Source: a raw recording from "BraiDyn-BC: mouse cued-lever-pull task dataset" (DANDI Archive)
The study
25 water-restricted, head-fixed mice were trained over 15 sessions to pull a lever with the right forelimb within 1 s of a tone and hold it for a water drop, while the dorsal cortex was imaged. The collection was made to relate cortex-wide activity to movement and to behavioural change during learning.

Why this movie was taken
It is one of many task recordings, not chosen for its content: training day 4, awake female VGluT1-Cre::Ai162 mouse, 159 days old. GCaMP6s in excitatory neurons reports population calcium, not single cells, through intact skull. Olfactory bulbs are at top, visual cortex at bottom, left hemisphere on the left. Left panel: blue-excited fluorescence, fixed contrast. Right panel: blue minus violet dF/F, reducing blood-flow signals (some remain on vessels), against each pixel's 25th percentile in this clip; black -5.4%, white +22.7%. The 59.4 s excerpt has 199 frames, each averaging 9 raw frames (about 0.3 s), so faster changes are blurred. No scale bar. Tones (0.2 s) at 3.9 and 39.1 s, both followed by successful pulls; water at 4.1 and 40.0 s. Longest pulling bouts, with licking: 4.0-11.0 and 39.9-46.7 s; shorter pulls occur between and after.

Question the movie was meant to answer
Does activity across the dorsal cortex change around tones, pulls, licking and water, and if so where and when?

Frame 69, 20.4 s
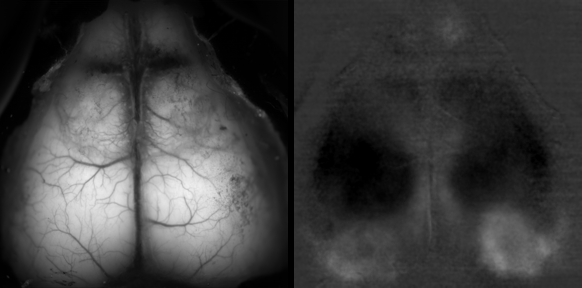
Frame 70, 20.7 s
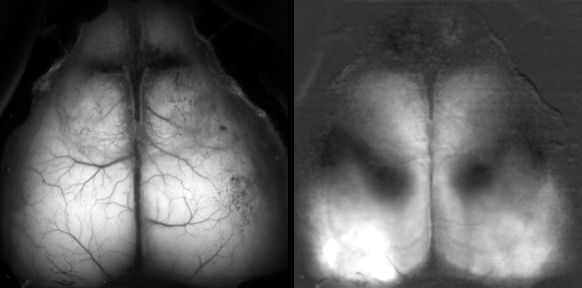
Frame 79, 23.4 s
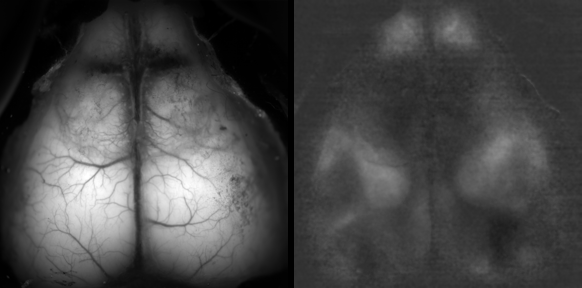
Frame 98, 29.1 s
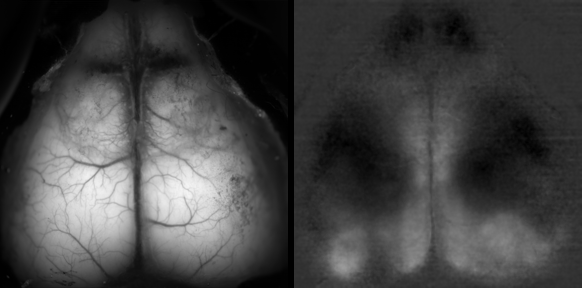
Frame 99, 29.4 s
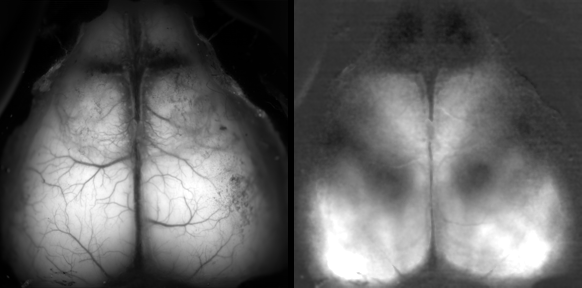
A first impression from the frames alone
Left medial field outlasts the right just after several short right-forelimb pulls. Seen: the left field is a round island while its partner is weaker or fading at about 20.1 s, 28.2 s (from the notes) and 52.8-53.1 s. Each follows a recorded pull (ending 19.2, 27.5 and 52.4 s) by roughly 0.4-1 s. The notes found no contralateral bias in amplitude, but a contralateral effect might appear as longer persistence after the pull. Inference: release of the lever, postural rebound of the right body side, or callosal inhibition of the right field. Three cases could be coincidence, and GCaMP6s decay alone would prolong whichever side had peaked higher.

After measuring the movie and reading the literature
Left patch outlasts right; pull link unproven
In one mouse a patch of left touch-and-posture cortex clearly stayed bright longer than its right twin after two of three named lever pulls, but large left-side excesses followed only 7 of 15 pull endings in that clip, no more often than chance timing gives, and no clear effect appeared in five other movies.

The tests that would settle this, hindlimb video and all sessions, could not be run. Those that could gave no clear support for a pull-offset effect, with a weak lean toward it.

The first reader saw a left medial somatosensory patch outlast its right partner after three short right-forelimb pulls. It is there, and its position suits hindlimb or trunk cortex, though no map was registered. After two of the three pulls, ending at 27.5 and 52.4 s, the left is brighter by up to 4.1 and 4.7% dF/F. After 19.2 s both sides fall together and only darker surroundings make the left look isolated. Motion is negligible and uncorrected blue light shows the same asymmetry.

In the same clip a left excess of at least 2.5% follows 7 of 15 pull endings, but randomly shifted times give 5.2 (p=0.23), and after 35.2 s the right outlasts the left. The average residual is +0.52%, positive in 9 of 15, one-sided p about 0.06 and sensitive to window and region. In five new movies 35 of 65 endings are positive, +0.15%, two-sided p=0.42, and none passes alone. Pooled, the test detects an extra 0.15 s delay or an added 1%.

Several results point the other way. Over 77 endings the left half-fall is later by a median 0.05 s, with 13 left-longer and 5 right-longer (p=0.036; new movies p=0.07). Left-only islands are more common after pulls than far from them in three of six movies. But right-only islands also rise after pulls in the pooled data, and the left-minus-right index does not (p=0.14); in the main clip it loses significance once gain is equalised. After-pull balance is close to that far from pulls. A small general lean therefore remains possible; a lag as large as the two named events is not general.

The best account, inferred, is that movement and its aftermath drive this region on both sides with a variable left-right remainder. Mainly bilateral activity with a smaller unilateral part is known in awake mice (PMC6510533). What is left as new is two unexplained events. Local contrast also hints at a relative right bias during pulls that relaxes later, absent in the main clip and reversed in one mouse.

The source aligns to pull onset; the passages read report no offset left-right comparison. Release, posture and callosal inhibition are all untested. The cameras film upper body and face, and 0.3 s frames cannot resolve a 0.05 s lag.

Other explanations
1. Contralateral post-release or postural signal after some pulls, or a small one after all (about 12%). For: 2 of 3 named events are large; half-fall lean p=0.036; in the main clip none of five other fields has a left lean at offsets. Against: other two clips of this mouse show +0.17%, p=0.58. Required tests not possible here: hindlimb video (cameras view upper body and face), lever trace and all sessions.
2. Callosal inhibition of the right field (about 2%). Untested; no fixed sign.
3. GCaMP6s decay from a higher peak, or unequal gain: explains part of the main clip's bias (left-right island index p=0.043 to 0.36 after gain equalising) but not 27.5 s (similar peaks) or 52.4 s (left stays up alone).
4. Blood-flow or vessel artefact (about 3%): raw blue shows the asymmetry and the effect is stronger away from the large vessel (y=188, p=0.033) than near it (y=172, p=0.23-0.32). The violet channel was not available separately.
5. Surround contrast: explains 19.2 s.
6. Relative right (ipsilateral) bias during pulls relaxing afterwards (about 5%): local post minus during +0.21 SD, p=0.009, six movies, positive in 5 of 6, but +0.02 in main and -0.30 in rec_16130958; absolute p=0.03-0.09; found after many tests.

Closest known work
Nearest: PMC6510533 (opened by keyword passages): widefield voltage/calcium imaging in awake mice; ongoing activity mainly bilateral, particularly in S1, with a smaller left-right component. Same: bilateral somatosensory fluctuation plus asymmetric residue. Differs: visual task, no pull offsets. Left as new: only the two large post-pull events, with no shown cause.
PMC9671502 (opened by passages): self-initiated lever pulls, limb somatosensory cortex most informative beforehand; bilateral activity used. Differs: before movement.
PMC10097678 (opened by passages): passive right-forelimb displacement, contralateral forelimb maps. Differs: passive, forelimb.
PMC12307678: source, opened. PMC13485463 and PMC12370711: abstracts only, not opened.

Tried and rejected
Absolute and local-contrast left-right signals; gain residuals; all offsets and 0.25-1.0 s pulls (31 pulls, +0.44%, two-sided p=0.15); onset and pre-offset windows (rec_16130701 leans left at ONSET too, p=0.039; the other five lean right at onset in absolute signal); lag; half-fall times; nine ROI positions; five windows; excursion counts (right excess exceeds chance in rec_16130958, 6/15, shifted mean 1.8); island counts; gain-equalised versions; positive controls. The first control (delayed copy of the right trace) lacked natural left-right noise and was replaced by a check. ROIs in other movies were placed by eye on variance maps; rec_16130701 is least certain. Many tests, no multiple-test correction. 
Processing: 9-frame averaging blurs timing to 0.3 s and cannot resolve a 0.05 s lag; violet subtraction is not the main cause; a per-pixel baseline shifts and scales a trace but cannot delay it, and shift tests plus gain correction allow for this; the 59.4 s excerpt has only 15 offsets, so chance clustering is easy. Fluorescence sums depth in the field and cannot give cells or layers.

